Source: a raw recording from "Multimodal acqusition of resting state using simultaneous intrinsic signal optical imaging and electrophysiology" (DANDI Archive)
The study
Sensorimotor cortex of two anesthetized squirrel monkeys was recorded at rest with intrinsic signal optical imaging and a 32-channel linear electrode array together, over 35 sessions, so that spontaneous blood-related fluctuations can be compared with local neural activity.

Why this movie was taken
It is one session of many, not chosen for what it shows. Adult male monkey W, no stimulus; array inserted at a somatosensory site. Label-free widefield imaging at 630 nm; single cells are not resolved. Left: still reference photo of surface vessels, contrast-stretched and repeated in every frame. Right: reflectance change (dR/R), fixed contrast from -0.038% (black) to +0.038% (white); mid-gray is none, darker usually means more deoxygenated hemoglobin, brighter less, a slow indirect sign of neural activity. Harsh black-and-white speckle is likely glare, electrode or noise. The data were already processed by the authors, apparently filtered to slow fluctuations, then smoothed by 0.7 px. The clip is raw frames 652-971 of 1460 (2 Hz), averaged in pairs: 160 frames, 1 s apart, 0-159 s. No motion correction by the archive summarizers; scale not recorded; view may be rotated or mirrored. The electrical recording is not shown.

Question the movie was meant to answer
Does reflectance fluctuate at rest without a stimulus, and if so where, how fast, and with what spatial pattern across tissue and vessels?

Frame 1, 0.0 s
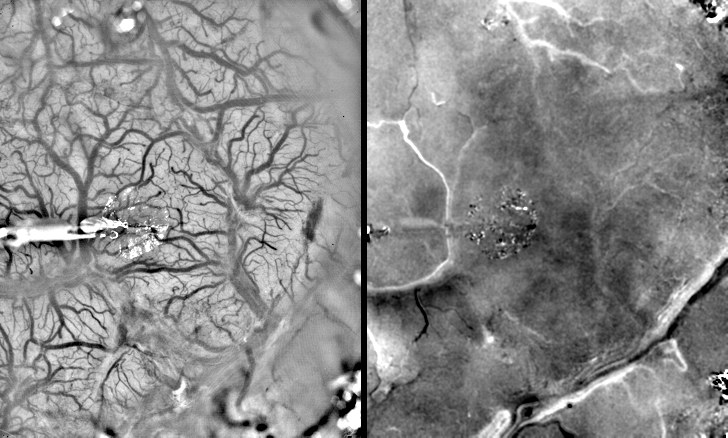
The system is the living sensorimotor cortex of an anesthetized monkey: neurons and glia fed by pial arteries and a capillary bed, and drained by converging surface veins. Hemoglobin is the natural contrast. At 630 nm deoxygenated hemoglobin absorbs far more than oxygenated, so the dark trees in the reference are probably mostly veins. In cortex generally, active neurons raise oxygen use and, through neurovascular coupling, dilate arterioles, so inflow can wash deoxyhemoglobin out. Arteriolar vasomotion, breathing and blood pressure also move blood without local neural drive. With no stimulus, the recording asks which spontaneous fluctuations arise, and where.

The cortex is already uneven at this moment. Tissue between the array and the large central vein holds broad, soft-edged darker patches, suggesting slightly more deoxyhemoglobin or blood volume, while tissue farther out is paler. Veins differ too. One limb of the vein behind the array is strongly bright, consistent with better-oxygenated or less blood; after its sister limb joins, the brightness is strongest on that limb's side of the wider trunk, as if its blood kept to its own lane. A small branch below is dark, and the central vein is nearly as dark as the tissue beside it. Drainage territories are therefore probably not in step. The paired bright and dark borders along the oblique band at the lower edge could instead reflect tissue movement. One frame cannot show rate or direction.

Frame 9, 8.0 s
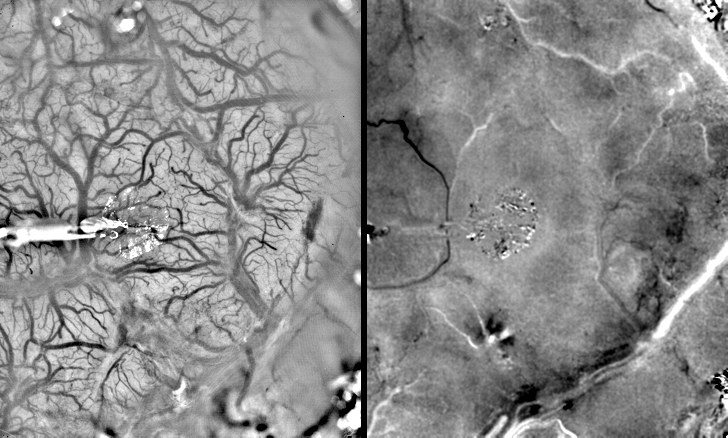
The cortex's blood oxygenation reverses locally within seconds, with no stimulus. Between the array and the central vein, the dark patches clear to near neutral by about 6 s, suggesting that inflow is washing out deoxyhemoglobin or blood volume is falling. Meanwhile, tissue beyond the central vein darkens in patches.

The veins follow separate schedules. The central vein and its upper tributary darken by 3-5 s, while the outer cortex near that tributary is also dark, and lighten again by 7-8 s, so no delay of several seconds between tissue and vein is evident. The bright limb of the vein behind the array stays bright until about 5 s, then turns dark by 7 s and darker still by 8 s, while its sister limb remains bright. Below their junction the dark blood keeps to one side of the trunk beside the paler stream, as laminar flow in a vein would allow. The small dark branch below fades out. A body-wide pulse of pressure or oxygenation alone would not easily produce such opposite changes. Local vasomotion or neural activity could. The upper oblique band is now solidly bright, which favors a blood change there over movement.

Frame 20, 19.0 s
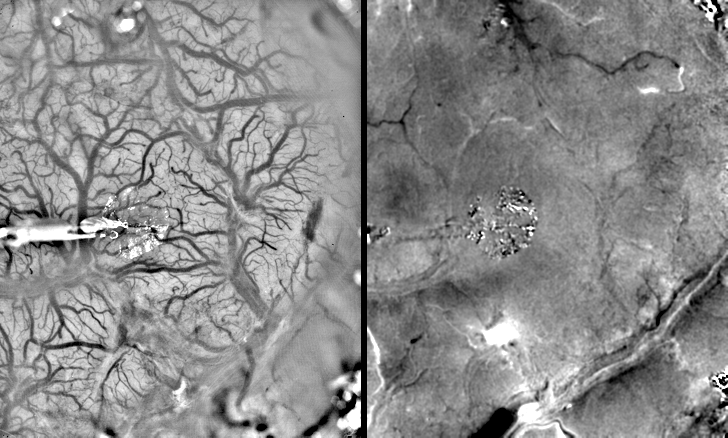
Two local deoxygenation events build and resolve with no stimulus. Tissue beyond the central vein and a strip beside the oblique band darken together to a peak around 12 s, fade by 17 s and are nearly neutral at 19 s. Tissue around the array changes little, so this looks regional. Probably inflow briefly fell behind oxygen use and then recovered, through vasomotion or a change in local activity; reflectance alone cannot separate them.

While that patch is darkest, the central vein and its upper tributary brighten, peaking at 13-14 s, so the blood passing through them is probably not the patch's own. It seems to come from the outer cortex at the tributary's far end, which pales strongly at the same time. Both return toward neutral or faintly dark by 18-19 s. The vein behind the array clears by about 15 s, whereas the upper venous tree turns from bright to dark. These reversals take several seconds, though filtering may shape their tempo.

The oblique band regains paired bright and dark borders, so movement or vessel-width change there is less excluded than I suggested.

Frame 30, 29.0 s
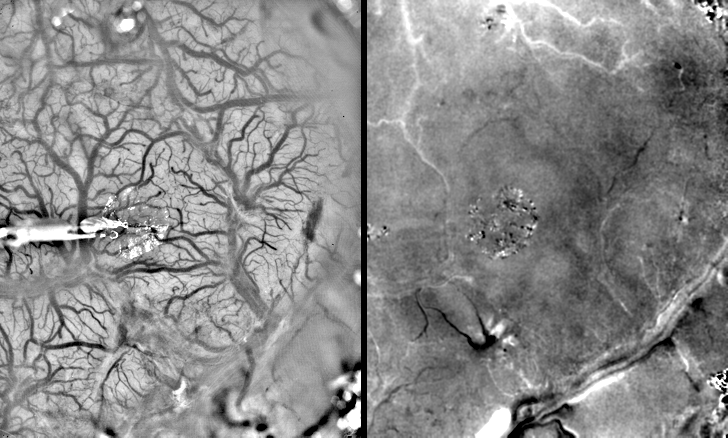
The cortex swings back the other way with no stimulus. Beyond the central vein, tissue that darkened at 12 s overshoots to pale from about 21 to 27 s, then returns toward gray by 29 s, as if inflow briefly exceeded oxygen use.

The central vein carries two kinds of blood at once. From about 23 to 26 s a dark lane runs along its array side, continuing a thin dark branch from the upper cortex, while a pale lane on the other side continues a second tributary that drains the pale patch. The upper tributary itself is only faintly dark. Streams from different territories sharing one vein explain this better than a long drainage delay after the 12 s event; slight movement or width change may contribute.

The fastest change comes last: between 27 and 29 s the upper venous tree turns bright, as does the vein behind the array, dark at 24-26 s. Upper tissue pales with them, suggesting a shared rise in inflow. It is not global: the small branch below the array darkens, and tissue between array and central vein dims.

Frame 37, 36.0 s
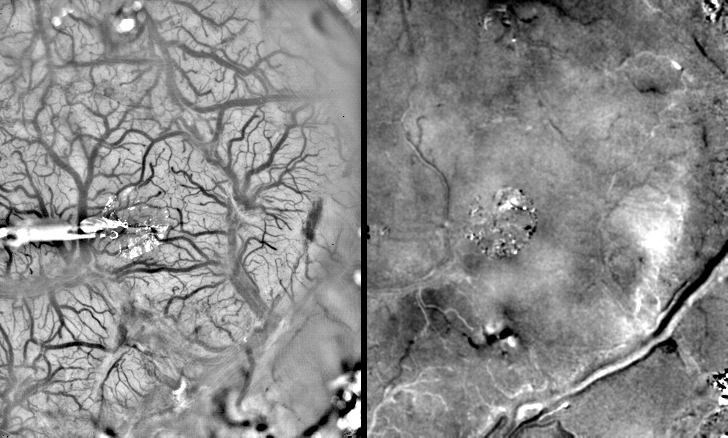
The cortex now deoxygenates and reoxygenates in separate patches a short distance apart, again without stimulus. Two soft-edged dark patches beside the central vein and its upper tributary deepen to about 31-32 s and are mostly gone by 36 s, although the lower one persists faintly. Next to them, tissue beyond the central vein pales strongly from 32 to 36 s, its fine branches near the oblique band brightening early. Probably local arterioles dilated and fresh blood diluted deoxyhemoglobin there. Whether neurons drove this cannot be seen. This territory was last pale at 21-27 s, a spacing compatible with slow vasomotion, but two episodes do not establish a rhythm.

The upper territory does the reverse: tissue and veins peak near 30-31 s, then dim, the uppermost cortex turning dark by 36 s. The vein behind the array stays bright to 32-33 s, then fades in step with the tissue around its own bright limb, so its signal probably reports that catchment rather than late drainage from the uppermost cortex. The small branch below the array goes from dark to pale, so territories remain out of step.

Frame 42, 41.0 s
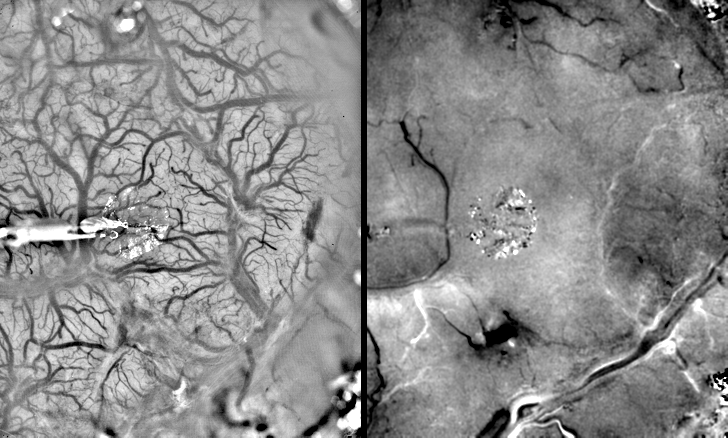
The cortex beyond the central vein loses its oxygen surplus within seconds: tissue still strongly pale at 37 s is near neutral by 40 s and clearly dark at 41 s, so inflow has probably dropped below oxygen use. The darkening stops close to the central vein and its upper tributary, which now show as a thin pale line. That line is probably a lane of better-oxygenated blood passing through from a catchment that is still pale, although a shift of the vessel edge could also produce it.

Delayed drainage is plausible only in the uppermost cortex, whose tissue is darkest around 37-38 s and then lightens, while vessels crossing it look sharpest at 40-41 s. The limb of the vein behind the array darkens steadily to about 40 s as tissue around it turns slightly dark, with no lag of several seconds. Just below the large vein it joins, tissue instead goes from dark to pale together with its own small branch, so neighboring territories again differ. The oblique band's bright and dark borders rearrange, favoring movement or width change there.

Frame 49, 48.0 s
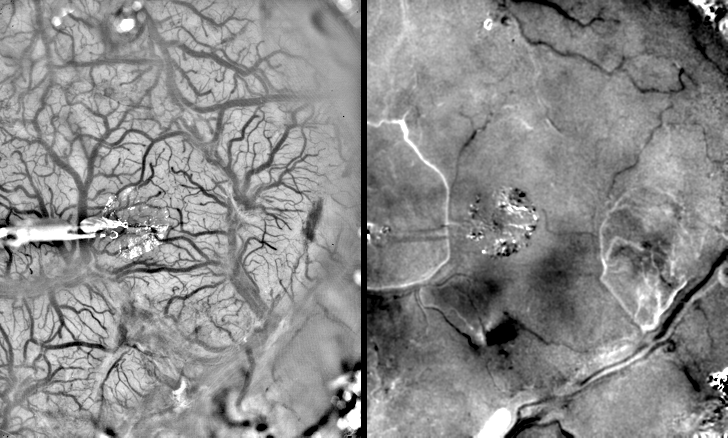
The cortex shows an oxygen deficit in one territory and then another. Tissue beyond the central vein keeps darkening to about 43-44 s, then recovers and is partly pale by 48 s, so inflow has probably caught up with oxygen use. While this deficit is deepest, the central vein skirts it as a bright lane, brightest near the oblique band at 44-46 s, so the lane carries better-oxygenated blood from another catchment. From 46 s, fine branches inside the still-dark patch brighten toward the oblique band, perhaps carrying the first fresher blood, although changes in vessel width could contribute.

As that patch recovers, two soft-edged dark patches appear between the array and central vein from about 44-46 s and deepen to 48 s. Tissue below the large vein also flips from pale to dark. They emerge separately rather than as a visible spreading front, which fits local vasomotion or changing neural activity.

Behind the array, the vein's limb swings from dark to bright by 46-48 s as tissue around it pales from about 44 s. The central vein's upper tributary stays near neutral to 46 s and is only faintly dark at 48 s.

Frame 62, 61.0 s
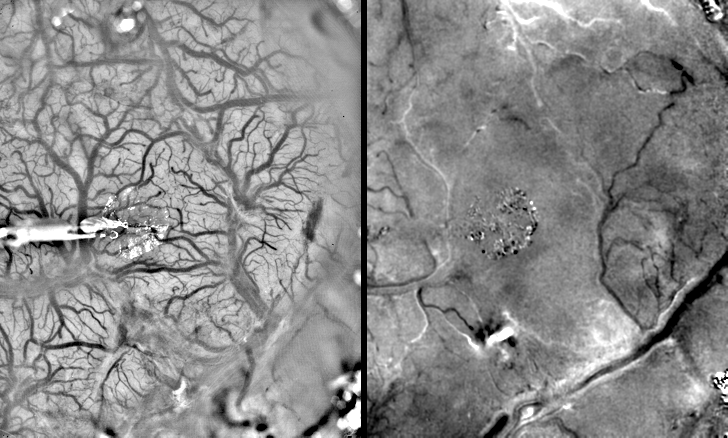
The cortex beyond the central vein completes another swing with no stimulus. It is palest around 50-54 s, as inflow probably exceeds oxygen use, then dims from 57 s and is near neutral or faintly dark by 61 s, with darker fine branches. Earlier pale phases came at 21-27 and 32-36 s, so the spacing is irregular, which weakens my suggestion of a steady vasomotion rhythm here.

Fine branches in this patch darken from about 57 s, while tissue around them is still partly pale, and the central vein darkens with them by 59-61 s. They also brightened ahead of tissue near 46 s. A delay of several seconds between tissue and vein therefore does not describe this territory; the branches may gather blood from a wider or deeper catchment, and vessel width or blood volume may contribute.

Across the central vein, the two dark patches clear by 54-57 s, and tissue next to the oblique band stays pale at 61 s, so the two sides have swapped. Upper tissue, pale at 50-54 s, returns to near neutral, while the uppermost cortex and its vessels brighten together by 59-61 s, a separate local swing.

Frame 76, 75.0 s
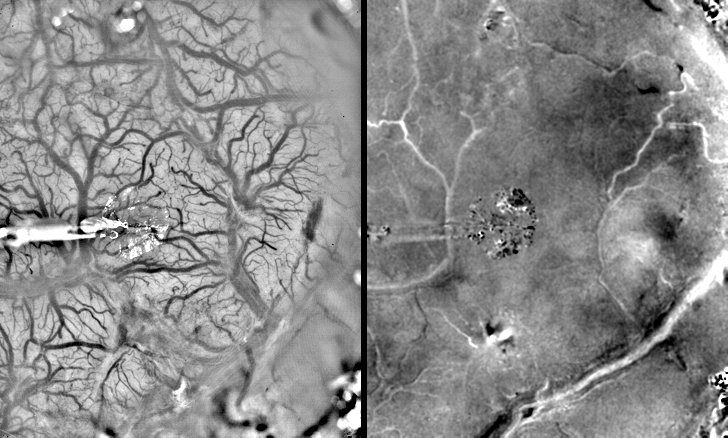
The cortex beyond the central vein recovers from its deficit before the vein that skirts it. Tissue and fine branches are darkest around 63-66 s. Tissue starts to pale by 68-70 s, while the central vein and its upper tributary stay dark, then fade by 73 s and turn bright by 75 s. Inflow has probably overtaken oxygen use in the patch. The vein's new bright blood, however, enters from the far end of the upper tributary, so it need not be the patch draining late.

Tissue beside that tributary is dark at 75 s just as the tributary brightens, again pointing to a source farther out. A compact dark spot also forms inside the recovering patch at 73-75 s, a deficit too local for a body-wide cause.

Between array and central vein, dark patches peak near 66 s and fade by 73 s. Around 64-70 s the two limbs behind the array carry opposite blood, one black and one pale, and these run side by side down the trunk without mixing, strong evidence for laminar streams. The black limb flips to bright after 72 s. Such near-joint venous reversal suggests that a shared circulatory swing may be added to local changes.

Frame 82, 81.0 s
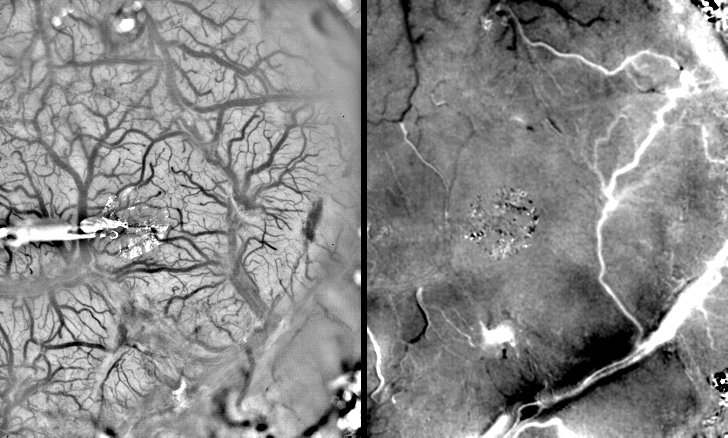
The central vein fills with better-oxygenated blood that arrives from beyond the recovering patch. Tissue in the patch is palest around 76-77 s and near neutral by 81 s, but the vein's brightness is continuous with the far end of its upper tributary, where the outermost cortex is also very bright. The vessel rises along its length from about 75 s; the upper tributary is near its full brightness by 78-79 s, while the trunk near the oblique band is still rising at 81 s, as blood moving downstream and meeting other streams would be. Some vein widening or narrowing may add to it. The compact dark spot fades by 80-81 s, so that local deficit was brief.

Other territories go the opposite way, weakening my suggestion of a shared circulatory swing. The uppermost veins turn from pale to dark from 78 s, and the vein behind the array darkens upstream of a junction while its continuation stays faintly bright, probably blood from different sources or at different stages of drainage. The small branch below the array also darkens. Tissue beside the oblique band becomes very dark as the band brightens, also opposing the central vein; a deficit or movement could explain that pairing.

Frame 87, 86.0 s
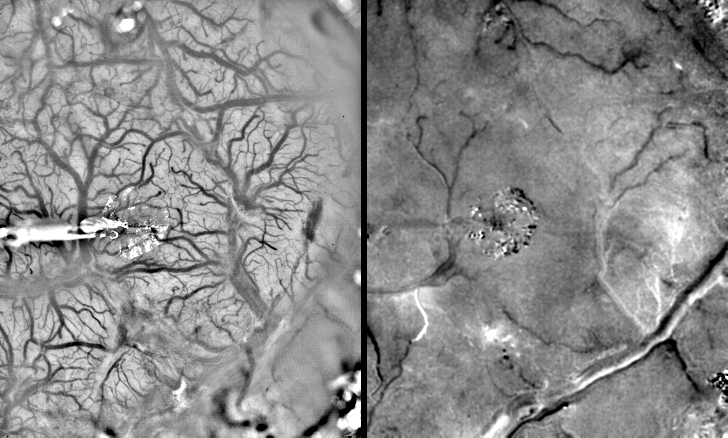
The central vein empties of its bright signal from upstream to downstream, as more deoxygenated blood entering through its tributaries would produce. The far branches of the upper tributary darken first, at 83-84 s, the tributary itself follows by 85-86 s, and the trunk toward the oblique band is still pale. Yet tissue around the tributary is pale from 83 s, so this blood probably left that tissue earlier or came from farther out; vein width may also contribute.

Behind the array, the sister limb is now the dark one. It darkens by 82-84 s, and its blood passes down its side of the trunk and reaches the large vein by 84-86 s, while the other limb is still pale and only starts to darken at 85-86 s. The small branch below flips the other way, to bright.

Beyond the central vein, a compact pale patch grows around brightening fine branches, probably local inflow, while tissue nearer the vein lags. The very dark strip beside the oblique band clears as the band regains its dark edge, so movement remains possible there.

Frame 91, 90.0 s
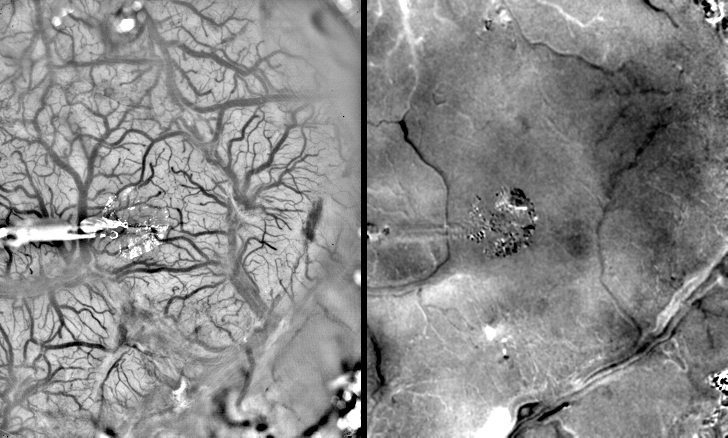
The cortex beyond the central vein spends its oxygen surplus within about 3 s: its pale patch and bright fine branches fade from 88 s, and by 90 s the tissue is dark, continuous with darkened tissue around the upper tributary. Inflow has probably fallen below oxygen use across both areas.

Vein and tissue timing disagree here. The tributary was blackest at 88-89 s and stands out less at 90 s, just as its surroundings become darkest, so that tissue cannot have supplied its early deoxygenated blood. A source farther out, or vein swelling, is likelier. The upper trunk turns from pale to dark by 89-90 s, following the tributary, but near the oblique band it only reaches neutral, perhaps because fine branches from tissue that was pale until 88 s also feed it.

Between array and central vein, a compact dark spot forms from 87-88 s and persists, a separate local deficit. The uppermost tissue and veins instead turn bright by 89-90 s. One branch of the vein behind the array blackens from a junction downward while its sister fades, suggesting that differently oxygenated streams meet there.

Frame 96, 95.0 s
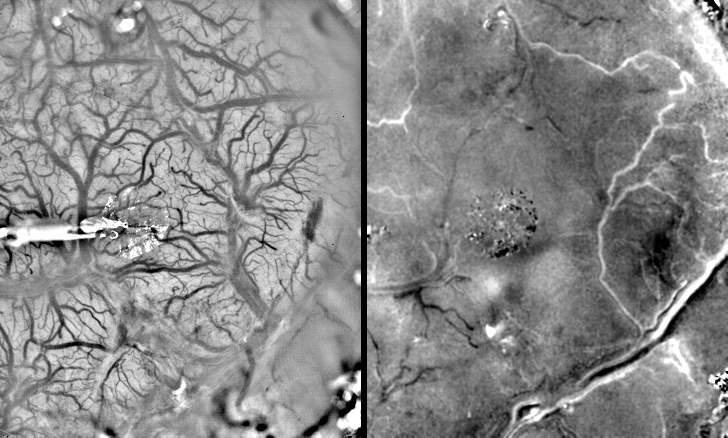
The central vein and its upper tributary reverse from dark to bright in about 4 s, again roughly from upstream to downstream. The far branches pale at 91 s, the tributary and a second side branch at 92 s, and the trunk down to the oblique band at 93-94 s. Tissue beside them stays dark, with a compact core deepest around 92-93 s and only partly cleared by 95 s. The bright blood therefore cannot come from that tissue now; it is probably blood from farther out.

The bright line is thinner than the broad reference vein, which might suggest a neighboring artery. But the line lies inside the dark tributary, follows its bends, and keeps to one part of the wider trunk after the side branches join. A stream of tributary blood flowing unmixed within the vein fits this better than an artery tracking every turn, though flow direction is not measured.

The black branch behind the array fades and turns faintly pale by 94-95 s, while the small branch below it begins to darken. The compact deficit near the array also largely clears. The oblique band's sharper bright and dark borders suggest movement there.

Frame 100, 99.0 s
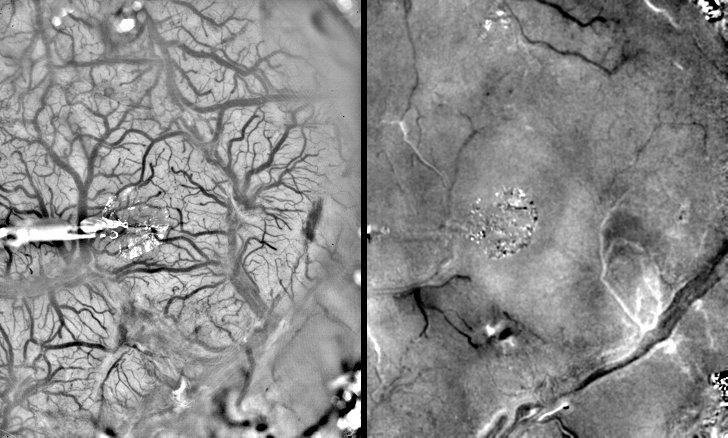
The cortex beyond the central vein regains oxygen unevenly, and its veins show both sides of the change. The tissue's darkest core clears from about 97 s, leaving only a shrinking crescent beside the trunk, and a pale patch forms around fine branches next to the oblique band, probably local inflow.

The vein's streams then part ways. The upper tributary's far end darkens at 97 s, the tributary loses its brightness by 98 s and turns faintly dark by 99 s, while the trunk near the oblique band grows brighter. The bright fine branches of the pale patch run toward that part of the trunk, so better-oxygenated local blood probably sustains it after the tributary has turned. Vessel width may contribute.

Behind the array, brightness fades at the upstream fork, leaving a thin pale lane a little farther down while the sister limb and trunk are dark. The small branch below the array darkens strongly, so territories remain out of step.

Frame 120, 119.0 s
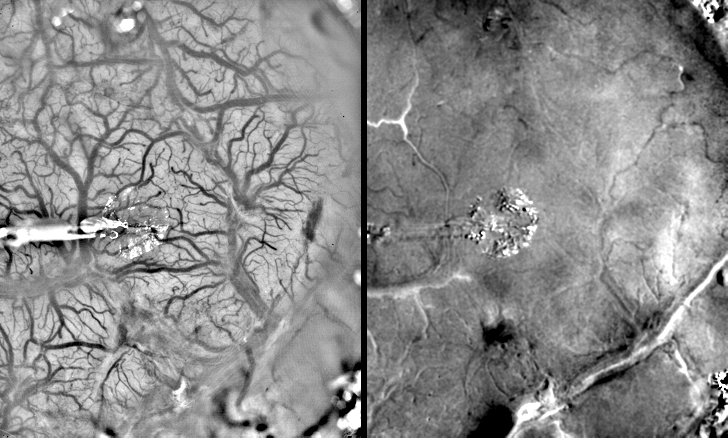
The central vein deoxygenates or fills, then begins to clear, with the tributary ahead of the trunk. Its upper tributary is faintly dark at 100-102 s while the trunk is still pale, nearly clears by 105-106 s, then blackens with the whole vessel by 109-112 s; the tributary has paled by 116 s while the trunk stays dark. Fine side branches blacken with it by 112 s as outer tissue dims, but that tissue then pales strongly by 119 s. Deoxygenated blood draining before fresh inflow arrives fits this; vein filling may add to it.

Behind the array, the upstream fork is dark at 102 s, but the sister limb turns bright and fills the trunk and the start of the large vein with pale blood at about 104-107 s. The other limb darkens only at 109-113 s, a separate event, and turns bright from upstream by 116-119 s. A branch across the oblique band also blackens at 109-112 s, suggesting a partly shared swing. It is not global: the uppermost veins and the small branch below the array are bright then. About 21 s separate this dark phase of the tributary from the one near 89 s, an interval that filtering may shape.

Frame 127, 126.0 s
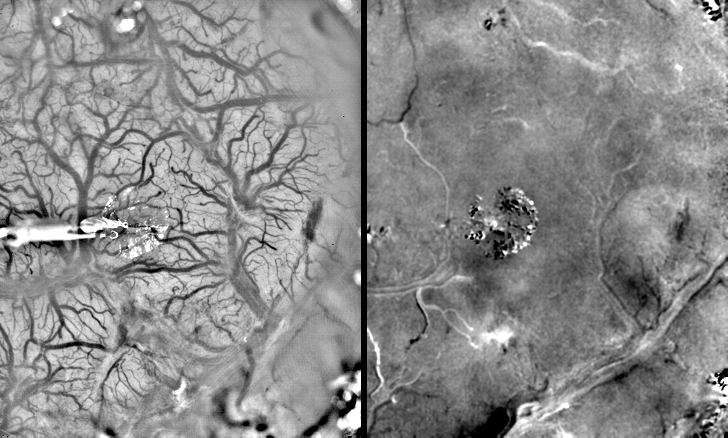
The cortex beyond the central vein spends another oxygen surplus: its strongly pale patch holds to about 122 s, fades by 124-126 s, and a compact dark core forms beside the oblique band by 126 s. Fine branches there were already dark and sharpen from 122 s, before the tissue around them darkens. As at 57 s, branches lead tissue, perhaps because they gather blood from a wider or deeper catchment.

The central vein divides between sources. Its upper tributaries are pale at 120-122 s and fade to near neutral by 126 s, still paler than the darkening core, while the trunk near the oblique band stays faintly dark, probably joined by the dark fine branches.

Behind the array, the upstream vessel goes from bright to dark down to its junction while the continuation brightens, as blood passing along it, or a second inflow at the junction, would produce. Below the array, a compact dark spot turns bright within about 4 s, joined by brightening fine vessels. Local inflow is possible, but the spot's hard, saturated edges mean movement or glare may contribute. Part of the neighboring small branch blackens. The uppermost cortex and a vessel there pale too.

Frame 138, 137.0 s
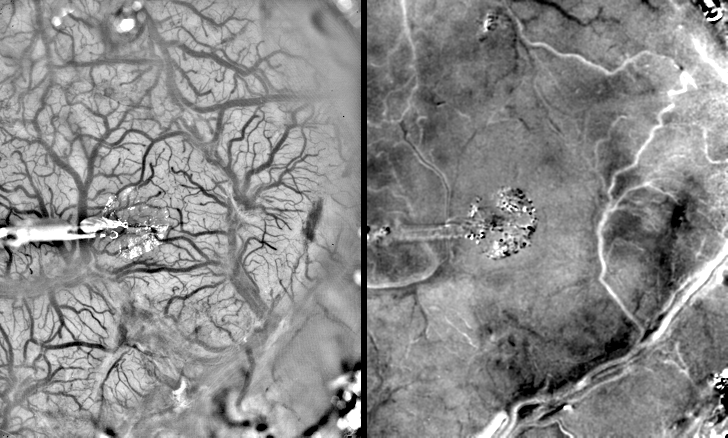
The central vein swings from filled or deoxygenated to the opposite state, largely against the tissue it skirts. It blackens by 130-132 s as the dark core beside the oblique band clears and a pale patch with bright fine branches forms. By 135-137 s it turns strongly bright along its length, continuous with the uppermost vessel, while tissue inside its bend goes dark in patches. Blood from the outer cortex passing this tissue would produce the opposition. Its tributary was also dark near 31, 63, 89 and 110 s, so the spacing runs from about 20 to over 30 s, and slow filtering alone can make fluctuations recur on this scale; a regular vasomotion rhythm is not established.

Behind the array, the vessel again darkens from upstream to the large vein by 132-134 s, then pales. The local brightening below the array peaks near 132-133 s and is gone by 137 s; several fine vessels brighten with it. Paired edges along the electrode shaft change with this vein, suggesting slight movement or stray light, which may also contribute to the oblique band's black-to-bright swing.

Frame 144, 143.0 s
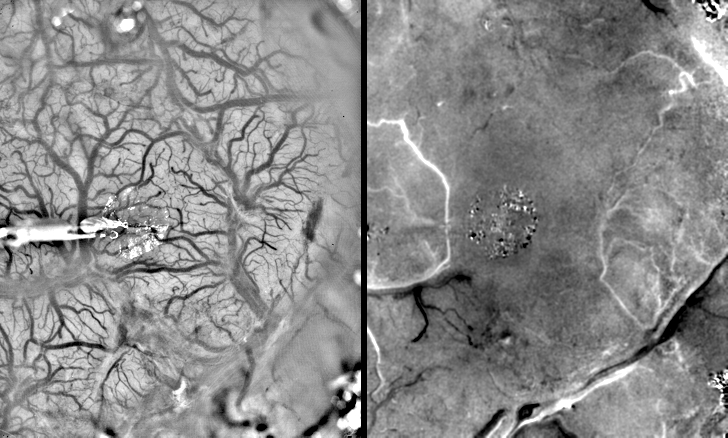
The cortex beyond the central vein pays back its oxygen deficit as the vein comes off its bright peak. The vein stays bright to about 140 s, then fades, with the upper tributary almost gone by 143 s while the trunk is still faintly pale, so the change again reaches the tributary first. Fine branches brighten inside the dark core from 140 s, and the tissue around them clears by 142-143 s, so fresher blood has probably reached their catchment. Opposition between vein and tissue is only partial: tissue inside the upper bend stayed pale while the vein was bright, and trunk and tissue are both pale at 143 s. The vein carries a blend of neighboring and distant catchments.

Behind the array, one limb turns intensely bright, and its bright lane runs down the trunk and along one side of the large vein by 140-141 s; its upstream part then fades, suggesting passage along it. The small branch below blackens from 139 s and its dark blood enters the large vein on the other side, keeping adjacent territories opposed and their streams apart. The upper oblique band flips from bright to dark as its lower part stays bright, where movement may contribute.

